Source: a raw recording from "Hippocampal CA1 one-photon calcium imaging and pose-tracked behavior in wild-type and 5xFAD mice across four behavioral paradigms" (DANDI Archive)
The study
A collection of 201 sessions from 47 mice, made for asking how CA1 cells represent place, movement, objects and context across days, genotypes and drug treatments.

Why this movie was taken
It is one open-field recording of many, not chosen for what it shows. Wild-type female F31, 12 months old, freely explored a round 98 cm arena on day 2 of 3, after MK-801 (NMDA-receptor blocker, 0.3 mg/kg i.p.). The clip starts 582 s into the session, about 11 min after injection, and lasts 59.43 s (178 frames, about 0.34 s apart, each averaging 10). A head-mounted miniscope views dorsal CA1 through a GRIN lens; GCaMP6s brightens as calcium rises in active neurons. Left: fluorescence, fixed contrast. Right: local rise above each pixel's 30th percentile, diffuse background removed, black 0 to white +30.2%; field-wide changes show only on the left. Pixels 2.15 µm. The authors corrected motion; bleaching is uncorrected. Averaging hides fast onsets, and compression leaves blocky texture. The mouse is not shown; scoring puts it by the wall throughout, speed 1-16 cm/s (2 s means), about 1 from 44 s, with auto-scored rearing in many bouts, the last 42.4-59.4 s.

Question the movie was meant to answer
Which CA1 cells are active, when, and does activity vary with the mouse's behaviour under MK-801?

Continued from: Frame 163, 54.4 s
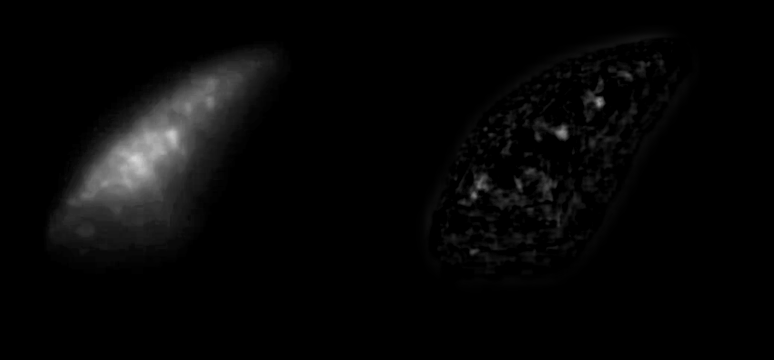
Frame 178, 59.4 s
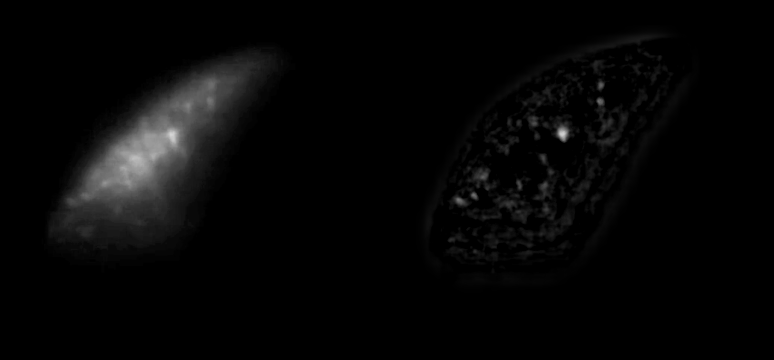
The CA1 cell just beginning to fire at 54.4 s has completed the rise of a strong calcium transient. It reaches the display ceiling by 55.1 s, stays bright until about 57.1 s, then declines only slowly, and raw fluorescence brightens at the same site. A fast rise with this slow tail fits a spike burst, with GCaMP6s decay and perhaps later spikes prolonging it. The faint site 50 µm away does not follow, supporting a separate source.

Toward the sparsely labelled end, a compact source strengthens to about 57.1 s, then weakens as another about 30 µm away emerges from 57.8 s and roughly matches it by 59.4 s, probably neighbouring cells firing in turn. The soma that fired near 35.9 s, lying between these and the central cell, also rises to about 56.4 s and fades, probably through a few renewed spikes.

The cell that burst near 35.3 s fades to a remnant. A second spot about 35 µm from it, at the site active at 28.5 s, stays weakly raised from about 55.4 s onwards, so it is more likely modest local firing than a last-frame change. Near-immobility and scored rearing continue while individual cells turn over, so the clip shows sparse firing persisting under MK-801 but cannot isolate the drug's effect.

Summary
CA1 pyramidal cells fire when excitation overcomes local inhibition; spikes admit calcium, which GCaMP6s reports with slow decay. The sensor's promoter is not cell-type specific, so pyramidal identity is likely rather than shown. Over this minute, small, changing sets of cells were active. A central cell fired from about 2 s, and by 13.4–14.1 s a site about 50 µm away matched it. Activity then passed to cells at both ends of the band (15–17 s) before a lull (19–23 s). Another central cell fired at 23.2 s, reached the display ceiling by 24.2 s and stayed there to about 34 s. After 34.6 s a cell about 110 µm away took over and held the ceiling from 38.9 to about 50 s, while one 320 µm from it surged by 42.3 s and faded. Near 52 s the layer was quiet. At 54.4 s the central cell active at 23.2 s probably fired again. Alongside this cellular turnover, diffuse fluorescence rose about 15% around the fastest run (peak 12.4 s), stayed raised at 21–29 s, and fell about 19% between 43 and 49 s as the mouse nearly stopped, with a partial rebound at 52 s.

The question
The movie answers this partly. It shows clearly which sites were active and roughly when: the central pair (14.1 s), the central cell (24.2 s, probably again from 54.4 to 59.4 s), and the two distant cells leading at 43.0–45.0 s. Some sources may contain several cells. Behaviour is only weakly separable. Before the last rearing bout, the area of clearly raised cell-sized signal was the same inside and outside scored rearing (about 1,650 and 1,620 µm²) and did not rise with speed. It fell to about a quarter between 48 and 54 s, but starting some four seconds after the mouse nearly stopped, in a single episode and with single cells still firing. Diffuse brightness did tend to follow speed (rank correlation about 0.76 over the clip, 0.5 before 44 s). It followed speed in a 5xFAD mouse also given MK-801 and in one of two wild-type mice exploring without MK-801, so it is not clearly a drug effect. Out-of-focus cells, neuropil, blood flow and focus drift all feed this background (PMC5871355), so it is not a measure of spiking. Position and head direction are not shown. Spiking persisted under MK-801, but without a drug-free comparison in this mouse and arena its effect cannot be judged; elsewhere MK-801 lowered CA1 fluorescence and raised correlations between cells (PMC11592077).

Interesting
1. The central site active from 23.2 s decayed with small rebounds at 36 and 42 s, spent about eleven seconds below half its ceiling, and fired again at 54.4 s. Other sites also returned: the elongated source from the start (29–36 s), the site active at 28.5 s (weakly from about 52 s) and the soma active at 35.9 s (56 s). Same sites: fairly confident; cause, such as a preferred place, head direction or internal state: unknown. Test by extracting cell footprints and aligning events with tracking across the session.

2. One cell stays at the ceiling for about eleven seconds, spanning the near-stop at 44 s. Repeated bursts or a place field occupied by a slow mouse could explain this, as could altered inhibition under MK-801. Long elevation: confident; mechanism: a guess. Test with unclipped, deconvolved traces at full frame rate, compared with vehicle sessions.

3. Neighbours sometimes are active together (14.1 s) and sometimes in opposition (4–7 s). Shared input or local inhibition could contribute; chance and optical mixing are alternatives, and two-photon work found neighbouring place cells no more alike in firing location than distant ones (PMC12933062). Low confidence. Test whether correlation falls with distance after demixing, against time-shuffled controls, then use two-photon imaging.

4. The diffuse signal tracks speed although the tissue does not shift sideways. Movement-related neuropil activity or focus change could each explain it. Association: moderate, because much of it rests on the final still period; cause: unknown. Test with accelerometer data and a calcium-insensitive reference signal.

